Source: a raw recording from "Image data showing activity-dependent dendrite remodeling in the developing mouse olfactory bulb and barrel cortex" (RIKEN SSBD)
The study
The dataset concerns dendrite remodeling in developing mouse olfactory bulb and barrel cortex. Its calcium recordings cover the first postnatal week, when mitral cells prune their primary dendrites to a single glomerulus. They include pups and acute slices, recordings without a stimulus, and odour trials in control pups or pups whose sensory neurons express tetanus toxin light chain.

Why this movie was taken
It is one of the recordings with no recorded stimulus, from an awake, head-fixed postnatal day 3 mouse. Two-photon imaging of the glomerular layer; GCaMP6f (brighter when calcium rises) is in mitral/tufted cells, whose dendritic tufts fill the glomeruli. Left: fluorescence in grey, lightly smoothed. Right: dF/F of the same field, black (0 or less) through purple and orange to pale yellow (0.4 or more), blurred by 4 µm; the baseline is a running 120 s median, so slow changes are reduced, and falls below baseline are not shown. One plane, 509 x 509 µm, 1.99 µm per pixel; 499 frames, 0.564 s apart, 0 to 281 s. No motion or bleaching correction: movement and focus drift can change both panels, and fine speckle is noise. Dendrite remodeling cannot be seen on this timescale.

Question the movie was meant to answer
With no recorded stimulus, does calcium in mitral/tufted cells change over time, and if so where, when and over what area?

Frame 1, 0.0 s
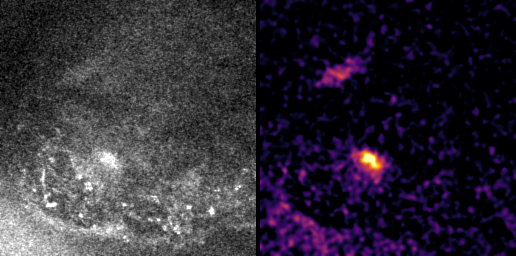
Mitral and tufted cells are the output neurons of the olfactory bulb. Their dendritic tufts fill glomeruli, where axons of sensory neurons expressing the same odorant receptor release glutamate onto them. Depolarisation opens voltage-gated calcium channels and NMDA receptors, so GCaMP6f brightens when the tufts are excited, lagging and outlasting the spikes. At postnatal day 3 many mitral cells still have several primary dendrites and are pruning toward one glomerulus. Activity that arises without a delivered odour could help that choice, and this recording asks whether it exists and whether it engages single glomeruli or broad territories.

The network is already active, and unevenly so. One compact territory, roughly 50 µm across with a weaker surround, has calcium well above its own baseline and is also bright in raw fluorescence; its size fits the tufts of one glomerulus. A second, elongated patch some 180 µm away is elevated more weakly, while most tissue between them is quiet, so the two are probably separate glomeruli active together by drive or by chance. The small bright points deeper in the labelled field are steady in dF/F and may be somata or dendrites in cross-section. The diffuse rise along the brightest edge of the field is probably fluorescence still settling at the start of imaging rather than firing.

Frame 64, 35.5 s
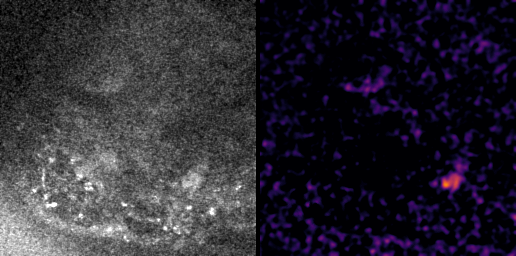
Mitral/tufted activity comes in brief bouts, usually one or two frames (0.6-1.1 s) long, that reuse the same few territories both singly and together. The first glomerulus fires again at 1.7 and 2.8 s, strongly at 9.6 and 19.2 s, and at 27.6 s. A glomerulus about 175 µm from it is active at 1.7 s, from 14.1 to 15.2 s and strongly at 28.8 s, so its rise at 35.5 s is another return. Wider groups form too. An oblique band about 200 µm long rises at 6.2 s, and again with the elongated territory at 9.0 s. At 19.2-19.7 s the first glomerulus, a neighbour about 65 µm from it, the band and the distant glomerulus are engaged within two frames. At 32.7 s the band, the first glomerulus and the elongated territory rise together and fade over about a second. Between bouts the tissue is silent for only a second or two.

Shared excitation within a tuft probably keeps each event local, with glutamate spillover and gap junctions synchronising sister cells. In other work, activity at this age persists with a nostril closed and in the isolated bulb, and depends on glutamate released between mitral/tufted dendrites [PMC11873734]; this movie cannot identify the trigger. The territories follow no fixed order, so no steadily travelling wave is seen.

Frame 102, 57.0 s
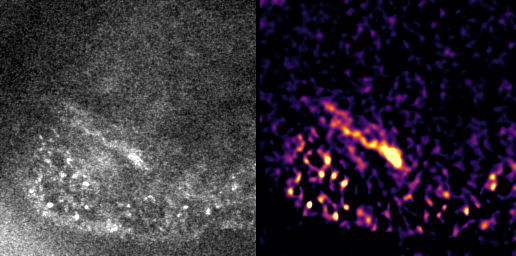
The activity continues as single territories and joint bouts, and at 56.4 s the tissue itself moves. At 37.2 s the first glomerulus and its neighbour about 65 µm away rise together. At 44.0 s the near end of the oblique band, beside the first glomerulus, is excited with the elongated territory; at 48.0 s most of the band joins it. At 51.9 s the band and the distant glomerulus are active together, joined by a thin process that is probably a labelled dendrite. The distant glomerulus also fires nearly alone at 44.6 and 55.9 s. These rises last one or two frames while the bright profiles stay almost in place, so they report tuft calcium rather than movement.

At 56.4 s the bright profiles have jumped 7-8 µm sideways and appear as sharp points in dF/F. Structure has moved against its own baseline there, so this is not synchronous firing. The long streak appears only in the next frame, at 57.0 s, along tissue already active at 48.0 and 51.9 s without displacement. It therefore probably contains real calcium, with displaced dendrites adding to it. The pup may have moved as the bulb became active, but one episode cannot show that.

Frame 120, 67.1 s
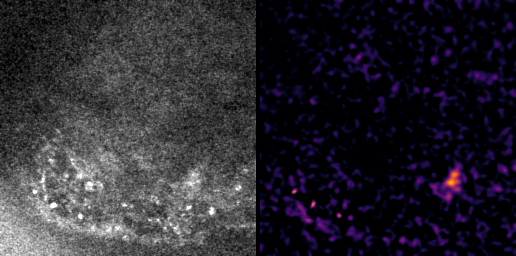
Tuft excitation outlives the start of the tissue shift but not the shift itself, and glomerular activity then continues in brief local bouts. The streak persists at 57.6 s and shrinks to its near end at 58.1 s, while the elongated territory brightens faintly. By 58.7 s it has gone, although the bright profiles stay displaced until 59.8 s. A lasting shift alone therefore cannot produce the streak; a real calcium rise in tufts or dendrites probably did, with displacement adding to it. By 60.4 s the tissue has largely moved back and the profiles lose most of their apparent signal. A faint trace returns along the same line at 63.8 s.

At 60.4 s the elongated territory is weakly active, and at 60.9 s the distant glomerulus is excited nearly alone. At 62.1 s a round territory next to the elongated one, about 250 µm from the distant glomerulus, rises together with it. The round territory fires again at 63.2 and 64.9 s without that partner, and the distant glomerulus at 66.6 and 67.1 s without the round one. Each set of tufts can thus be driven separately, so their pairing may be chance or intermittent shared drive.

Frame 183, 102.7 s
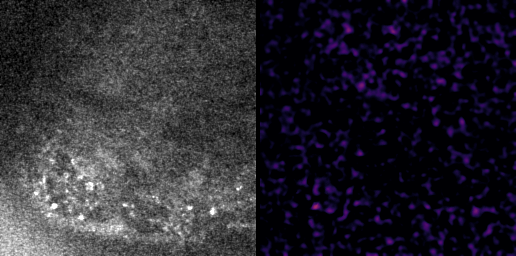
Mitral/tufted territories are excited again and again, often several together, with only short pauses. At 70.5 s the first glomerulus and its neighbour about 65 µm away both rise strongly; at 71.1 s the neighbour is still active and a thin process joins it to the distant glomerulus. At 74.5 s the first glomerulus is recruited with the distant and round territories, and 0.56 s later the far end of the oblique band takes over. At 80.7 s the distant glomerulus, the near end of the band and the round territory are active together. At 89.7 s the first, round and distant glomeruli rise together, and at 90.3 s the first glomerulus and its neighbour are strong instead. At 98.7 s the band, the first glomerulus and the round territory fire together. Between these bouts the distant glomerulus is nearly alone at 76.7 s, and the first at 85.2 s.

The bright profiles stay within about a micrometre or two of their usual place, so movement is unlikely to create this pattern. Shared drive acting on separate tufts would explain both the repeats and the changing partners. The quiet at 102.7 s is momentary: the distant glomerulus and round territory were active just 0.56 s before.

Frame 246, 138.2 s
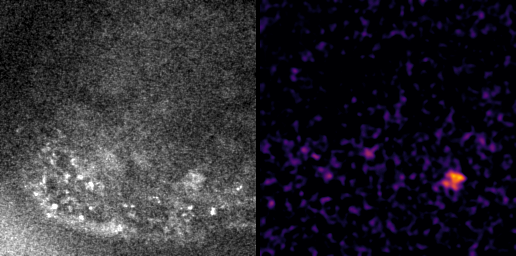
Mitral/tufted activity runs through several joint bouts, some of which pass through territories in quick succession. At 107.8 s the near end of the oblique band is strongly excited. At 108.3 s calcium extends along the band and through a thin process to the distant glomerulus, with another small patch over 200 µm from the band's brightest part. The first glomerulus follows at 108.9 s and the elongated territory, strongly, at 109.5 s. At 117.9 s the first glomerulus and its neighbour fire, and the band 0.56 s later. At 121.3 s the round territory is intense together with the first glomerulus. At 132.0 s the near end of the band, the first glomerulus, the distant glomerulus and the small far patch are all recruited; at 136.0 s the first glomerulus and its neighbour rise with the elongated territory.

The coupling is loose. The band fires without the distant glomerulus at 111.7 and 114.5 s, and that glomerulus is almost alone at 138.2 s. Correlated drive through dendrites or interneurons would explain this; with 0.56 s frames, spread cannot be told from separately timed inputs. The thin link could be dendrites carrying calcium. Silence lasts at most 2-3 s (105.0-107.2, 133.2-135.4 s), and the bright profiles barely move.

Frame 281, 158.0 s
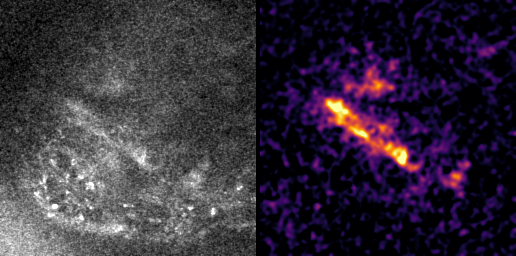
Mitral/tufted activity shifts rapidly between neighbourhoods and repeatedly engages the oblique band. At 138.8 s the round territory and a small remote patch rise. The first glomerulus and its neighbour follow at 139.4 s, and the band at 139.9 s with dF/F near 0.4 in places, fading by 141.1 s. At 141.6 s the round territory is excited with a dimmer flank. At 147.3 s the elongated territory and both ends of the band are active together, at 150.1 s the first glomerulus nearly alone, and at 154.0 s the far end of the band with the distant glomerulus.

At 158.0 s calcium is high along about 220 µm of the band, in the round territory and in the distant glomerulus. Only a faint spot at the band's far end is present 0.56 s earlier, so these tufts are recruited within about one frame; which leads is unresolved. The sharp line in raw fluorescence favours labelled dendrites, but three hot spots 70-90 µm apart could be adjacent glomeruli. The bright profiles neither shift nor lose sharpness, so calcium is the likely cause. Territories active separately before now join in, supporting loose, intermittent shared drive from sensory input or circuits within the bulb.

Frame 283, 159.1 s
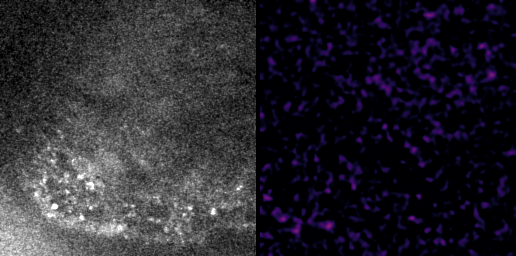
The joint bout passes from the band to the first glomerulus and ends within about 1.1 s, as tufts stop firing and clear calcium. The band, at or above dF/F 0.4 in places at 158.0 s, has dropped to little or nothing along most of its length 0.56 s later. Most rises in this recording, in rounded as well as elongated territories, fade this fast. GCaMP6f signals in dendrites have elsewhere halved in roughly 0.3 s [PMC5138832], so only a small tail should remain after one frame. The bright profiles keep their positions and sharpness, so tissue leaving the focal plane is not needed to explain the loss.

At 158.6 s the first glomerulus, about 60 µm from the band's near end, is elevated, that end keeps a weaker signal, and the round territory is fading. At 117.9-118.5 and 139.4-139.9 s the first glomerulus preceded the band, so the order is not fixed and this switch is not firm evidence of activity spreading from band to glomerulus. By 159.1 s no glomerulus stands out and the central tissue is back near its usual level, which gives no sign of inhibition.

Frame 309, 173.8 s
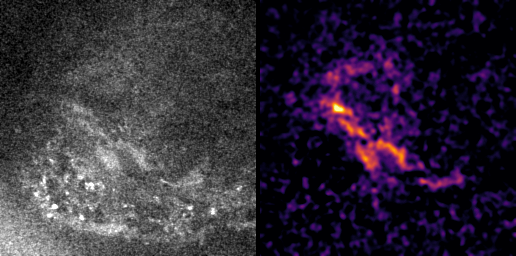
Mitral/tufted activity returns as local bouts, one of them very strong, and then engages a broad, linked set of territories. At 161.4 s the round and distant territories, about 245 µm apart, are weakly active. At 163.6 s the round territory fires strongly and alone, and 0.56 s later its elongated neighbour, about 60 µm away, takes over. At 165.9 s the first glomerulus is intensely excited, reaching dF/F 0.4 or more, while the elongated territory is moderate; at 166.5 s the distant glomerulus is strongest. These confined rises show that even adjacent glomeruli can be driven separately. At 170.4 s the near end of the band and the distant glomerulus rise together.

After a brief lull, the first glomerulus, the far end of the band and the distant glomerulus start to rise at 173.2 s. By 173.8 s the oblique band, about 200 µm long and forked into the first glomerulus, is elevated with a weaker arc over the elongated territory and a thin process leading to the distant glomerulus. That process is visible in raw fluorescence, so labelled dendrites probably contribute. The bright profiles keep their place and sharpness, and the joint pattern has recurred, which favours shared drive over a repeated movement.

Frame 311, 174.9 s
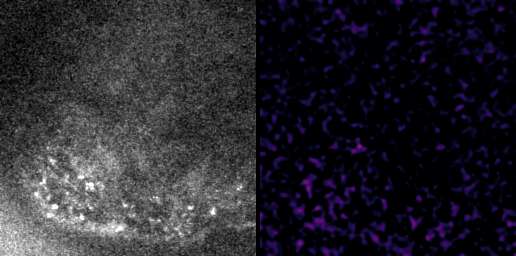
Mitral/tufted activity passes from the linked set to one compact territory and then stops, all within 1.1 s. By 174.4 s the forked band, the thin process and the distant territory are near baseline. The round territory, a core about 50 µm across some 85 µm from the band's brightest end, now reaches dF/F 0.4 or more and brightens in raw fluorescence. Its size and soft edge fit one glomerulus's tufts firing together, perhaps in a late burst driven by glutamate from sensory axons or neighbouring dendrites. By 174.9 s it too has gone, and no glomerulus stands out.

This rounded event vanishes as abruptly as the bands, while the bright profiles hold position and sharpness. Abrupt loss is thus the usual behaviour of these tufts and not a sign of tissue leaving the focal plane: firing ends and calcium and indicator relax within about one frame. The core peaks after the band here, but the round territory was active with the band at 158.0 s. The order therefore does not show activity spreading from band to core.

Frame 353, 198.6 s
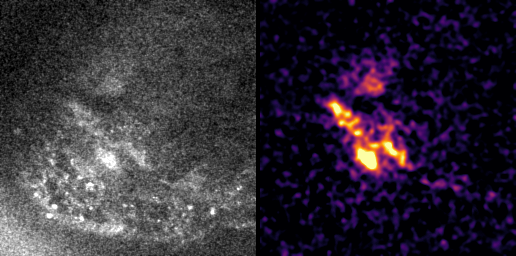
Mitral/tufted activity restarts with a strong band, continues as smaller bouts, pauses, and then builds one of the strongest joint bouts so far. At 177.7 s the oblique band is intense along its length; at 178.3 s it weakens while the first and distant glomeruli rise. At 184.5-185.1 s the first glomerulus and then the round and distant territories are moderately active. At 186.8 s both ends of the band and the elongated territory rise together. From about 190 to 192 s the tufts are nearly silent. The near end of the band then fires at 193.0-193.5 s, the distant glomerulus strongly and alone at 194.1 s, and both ends of the band at 194.7 s.

At 198.6 s the band and the first glomerulus are intense together, the first reaching dF/F 0.4 or more, and the round territory joins; all brighten in raw fluorescence. The parts rise in changing proportions while the bright profiles keep position and sharpness. One process slipping into focus would not do this, so tufts of adjacent glomeruli are probably excited semi-independently, with stronger shared drive recruiting more of them. Even this bout leaves most of the field quiet, and no leader is resolved.

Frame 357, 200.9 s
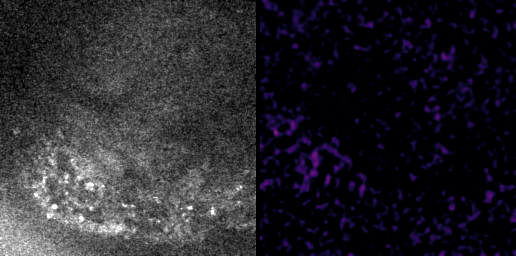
The strong joint bout collapses within 0.56 s, and the tissue then falls nearly silent. At 199.2 s the first glomerulus, which had reached dF/F 0.4 or more, is close to baseline, and only faint traces of the band remain. At 199.7 s the first glomerulus and the adjoining end of the band are weakly elevated again, and at 200.3 s the round and elongated territories are faintly raised instead. By 200.9 s none stands out.

The collapse fits tufts that stop firing together: most rises in this recording have largely faded by the next frame. Calcium clearance alone would not give a fall followed by a partial return, so a few tufts were probably weakly re-excited after the main burst. The bright profiles keep position and sharpness throughout, which makes a change of focal plane an unlikely cause. The central tissue ends about 5% below its running baseline. Because that baseline includes frequent activity, a lull in ongoing firing would lower it without any active inhibition.

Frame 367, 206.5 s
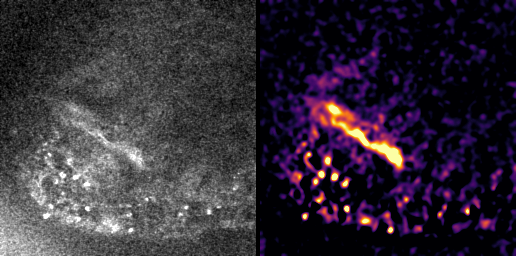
Mitral/tufted activity moves through local bouts, pauses for about 2 s, and then bursts as the tissue begins to shift. At 202.0 s the distant glomerulus is excited almost alone. At 202.6 s it is quiet, while the near end of the oblique band, roughly 120 µm away, and the first glomerulus are active with the bright profiles in place; both weaken at 203.1 s. No territory stands out from 203.7 to 205.4 s.

At 206.0 s the first glomerulus reaches dF/F 0.4 or more and its neighbour joins, while the bright profiles have moved only about 2 µm. At 206.5 s the profiles have jumped about 8 µm the other way and light up as sharp points beside tissue at or below baseline, which is displacement rather than synchronous firing. In that frame the first glomerulus has faded and a band nearly 200 µm long reaches 0.4 or more. The same band has fired at 158.0 and 177.7 s without displacement, and tufts were already excited 0.56 s before the large jump, so real calcium probably contributes; displaced dendrites may sharpen it. As at 57.0 s, the pup may have moved when the bulb became active, but cause and effect are unresolved.

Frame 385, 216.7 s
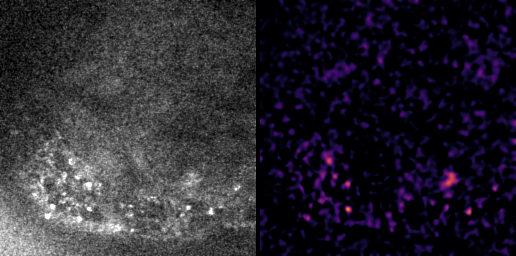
The tuft activity continues while the tissue stays displaced by 7-9 µm, until about 216 s. The intense band is gone by 207.1 s, in keeping with a calcium rise that ends within a frame, whereas the bright profiles keep their shifted arrangement. A lasting shift alone therefore cannot explain the band. A faint line at its near end persists with the profiles and is probably displaced structure.

At 207.1 s the elongated territory is strongly excited. At 209.9 s calcium rises diffusely over two broad lobes, one covering the elongated and round territories and the other the far end of the band, and at 211.0 s the round territory is active again. The elongated territory returns at 214.4 s. At 215.5 s the far end of the band rises, and at 216.1 s a joint bout engages the first glomerulus strongly, with the band and the elongated territory. By 216.7 s this has ended, the profiles have largely moved back, and the distant glomerulus is weakly active. The same territories thus fire in both tissue positions, which favours tuft calcium over movement as their source, although amplitudes during the displacement are uncertain.

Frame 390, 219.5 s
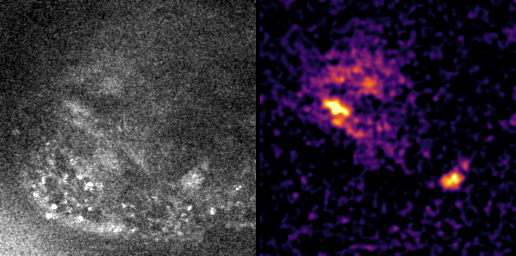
Mitral/tufted activity pauses for about 2 s, then many tufts are excited together within one 0.56 s frame interval. The distant territory fades by 217.2 s, and the last apparent signal from the bright profiles dies away as the tissue settles. At 218.9 s only one small patch, about 30 µm long, is active; by 219.5 s it is weak, so it is not clearly the seed of what follows.

At 219.5 s a core some 55 µm long, trailing along the oblique band, reaches dF/F 0.4 or more. A diffuse rise spans over 200 µm around it, and the distant territory, about 270 µm from the core, is strongly re-excited. The active tissue also brightens in raw fluorescence, while the bright profiles stay in place without lighting up. This favours calcium from several neighbouring glomeruli over displacement, although a small axial shift remains possible. Such near-simultaneous onset fits shared sensory or intrabulbar drive; any leading glomerulus is unresolved, and fast spread cannot be excluded.

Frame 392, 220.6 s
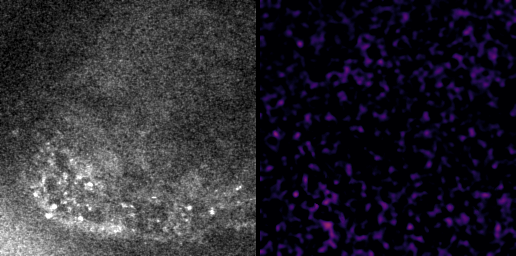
The joint bout ends within 1.1 s, and its territories lose calcium signal at different rates. By 220.1 s the intense core and the trailing band have fallen from dF/F 0.4 or more to near baseline. The diffuse territory above them stays faintly raised and the distant territory moderately so; by 220.6 s both are near baseline too. Their stepwise fade, matched by the distant territory dimming in raw fluorescence, fits tufts that stop firing and clear calcium over a few hundred milliseconds.

The core was the strongest signal yet left no tail. The same part of the band has usually lost nearly all its signal within one frame, at 158.0 and 177.7 s among others, and the bright profiles hold position and sharpness here. The likelier reading is that the core's tufts stopped firing first, while the distant ones fired a little longer or later. All of these territories therefore count as evidence of shared drive that ends at slightly different times. The central tissue lies only slightly below its running baseline, within its usual range between bouts, and does not indicate inhibition.

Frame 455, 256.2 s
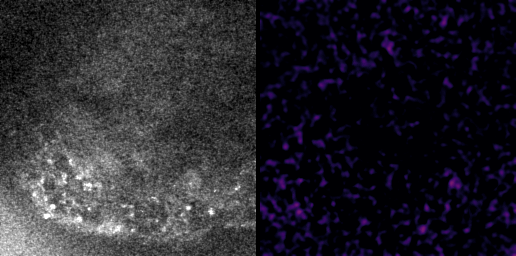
Mitral/tufted cells are recruited in a long run of bouts, several of them joint, with pauses of only a few seconds. At 222.9-224.0 s the first glomerulus is intensely excited for longer than usual, two successive frames at dF/F 0.4 or more, and the distant glomerulus joins at the start. At 226.8 s the first glomerulus and its adjoining neighbour, the round territory about 150 µm away with a diffuse flank, and the distant glomerulus about 180 µm away are all active. The first glomerulus fires strongly again at 230.2 s. The oblique band rises at 236.4 s and its far end alone at 238.1 s.

At 240.4 s the elongated and round territories lead; at 240.9 s the first glomerulus, its neighbour and the band dominate; at 241.5 s the elongated territory is raised again. A strong rise of the round territory at 243.8 s is likewise followed by the pair at 244.3 s, now with the neighbour stronger. The near end of the band fires at 248.3 and 251.7 s, the distant glomerulus at 252.2 s, and the pair at 255.0 s, before a lull at 256.2 s. This reshuffling, with the bright profiles shifting only slowly, fits loose shared drive on semi-independent glomeruli. The centre falls below its running baseline in pauses, probably through less ongoing activity.

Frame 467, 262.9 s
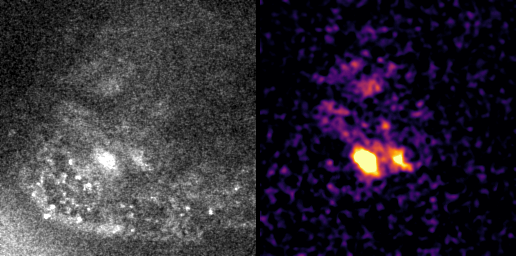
Mitral/tufted activity builds from single-glomerulus events, through a pause, to an intense joint bout. The distant glomerulus is excited at 257.3 s. At 258.4 s it has largely faded and the round territory, about 250 µm away, is active instead. At 259.6 s the round one is quiet and its elongated neighbour is weakly raised, with faint rises in the first glomerulus and band; at 260.1 s the near end of the band is active, and at 260.7 s the tufts are quiet.

The distant and round territories reappear weakly at 261.8 s, but at 262.4 s the tissue is again almost silent. Within the next frame the adjoining pair is strongly recruited: the first glomerulus, about 55 µm across, reaches dF/F 0.4 or more, with its neighbour some 65 µm away. The round territory joins moderately and the distant one stays silent. Raw fluorescence brightens while the bright profiles hold position and sharpness, favouring calcium.

The distant tufts precede wider activity here, but at 226.8 s all were active together. That argues against a fixed leader and fits loose sensory or intrabulbar drive.

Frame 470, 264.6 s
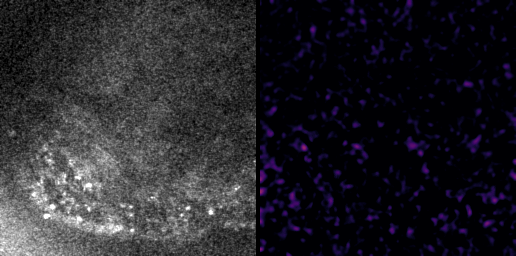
The joint bout ends in steps, and a different territory is raised before the tufts fall silent. At 263.5 s the adjoining pair has dropped from dF/F 0.4 or more to a moderate level, with its remaining signal centred on the same two spots and joined by a weaker arch of tissue. By 264.1 s the pair is at baseline. This intermediate step, with the bright profiles in place, fits tuft firing that continues briefly and then calcium clearance; most bouts end within a single frame, so the pair probably fired a little longer this time.

The round territory nearly fades at 263.5 s, and at 264.1 s its elongated neighbour, rather than the round core, is raised over roughly 100 µm. Those tufts were probably excited by separate, weak drive; one frame cannot show spread from the pair. By 264.6 s no territory stands out. The central tissue lies about 10% below its running baseline while the bright profiles keep their sharpness, so a lull in ongoing activity is more likely than a change of focus.

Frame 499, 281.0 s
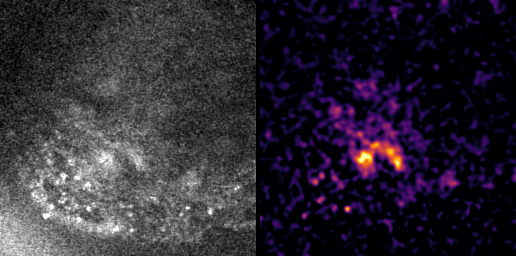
Mitral/tufted territories keep being recruited in changing combinations until the recording ends. At 265.8 s the elongated territory and the distant glomerulus are active. At 268.0 s both ends of the oblique band rise, followed at 268.6 s by the distant glomerulus. The elongated territory returns at 270.8 s, and the round territory with the band at 272.0 s. At 273.7 s only the elongated and round territories show a broad, weak rise. At 275.4 s they span about 140 µm while the adjoining pair is strongly active some 170 µm away, with the first glomerulus at dF/F 0.4 or more; 0.56 s later the distant glomerulus and the band's far end are raised instead. At 278.2 s the elongated territory and oblique band are weakly active. After about 2 s of near-silence the pair returns at 281.0 s with more equal members, joined by the same arch as at 263.5 s.

The recurring sites and changing balance fit loose shared drive to separate tufts. The tissue has drifted about 3.5 µm sideways over the last minute, which explains sharp profiles lighting up at 281.0 s and leaves amplitudes uncertain.

Overall, the movie supports intermittent activity without a recorded stimulus, from single glomeruli to linked groups. It does not distinguish sensory from intrabulbar origin, or show whether this activity guides pruning.

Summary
Mitral and tufted cells send dendritic tufts into glomeruli, where sensory axons excite them. GCaMP6f reports the resulting calcium rises, which come throughout the recording in brief bouts. Six main territories are reused: the first glomerulus, its neighbour about 65 µm away at the near end of an oblique band, the band's far end, a distant glomerulus about 175 µm from the first, and adjoining elongated and round territories. They fire singly (28.8, 165.9, 194.1 s) and together (19.2, 48.0, 70.5, 98.7, 108.3, 132.0, 158.0, 198.6, 226.8, 262.9 s). Joint bouts are present from the first 20 s; there is no lasting change from turn-taking to joint activity.

About 85% of rises above dF/F 0.12 last one frame (0.56 s), at rounded and elongated sites alike, and the pauses last at most about 3 s. The tissue jumps 7-9 µm sideways twice, at 56.4-59.8 and 206.5-216.1 s, and drifts slowly in the last minute. Otherwise the bright profiles shift little and stay sharp during bouts, so calcium rather than movement explains most of the signal.

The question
Largely answered. Without a recorded stimulus, mitral/tufted calcium does change over time. Events recur at fixed territories roughly 50 µm across and along a band about 200-250 µm long, every few seconds at each main site. Four or more of the six territories rise in the same frame 15 times, against two or three expected if they were independent, so drive is partly shared. Most of the field stays quiet even in strong bouts, and no steady field-wide wave is seen. Events shorter than a frame, true peaks above 0.4, amplitudes during the two displacements and the source of the drive remain unresolved. A companion recording of sensory axons from a day-4 pup shows almost no comparable brief local rises, though with a slower indicator. With other work placing this activity's origin inside the bulb and finding a glomerulus-specific patchwork from day 3 [PMC11873734], that favours an intrabulbar source without proving it here.

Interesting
1. The first glomerulus and its neighbour often rise together with changing balance (70.5, 198.6, 262.9, 281.0 s; correlation about 0.5), sometimes joined by an arch, yet each also fires without the other (150.1, 47.4 s). Unpruned mitral cells with dendrites in both could couple them. The co-activation is sure, the cause speculative; one obliquely cut glomerulus is possible. Test: sparse labelling with volumetric imaging, repeated after pruning.

2. The distant glomerulus tends to precede the round territory by one frame (92.5 then 93.1 s; 113.4 then 114.0 s), more often than chance; most other pairs show no consistent order. Delayed coupling is possible, and so is a contribution from the order in which lines are scanned. Moderate confidence. Test: faster imaging of both sites, with local silencing of one.

3. Tufts are active as both displacements begin (55.9-57.0 and 206.0-206.5 s). Pup movement or arousal might coincide with bulb excitation, or movement might add to the signal. Low confidence, from two episodes in a recording with frequent bouts. Test: a calcium-insensitive second fluorophore, body tracking and fast axial imaging.

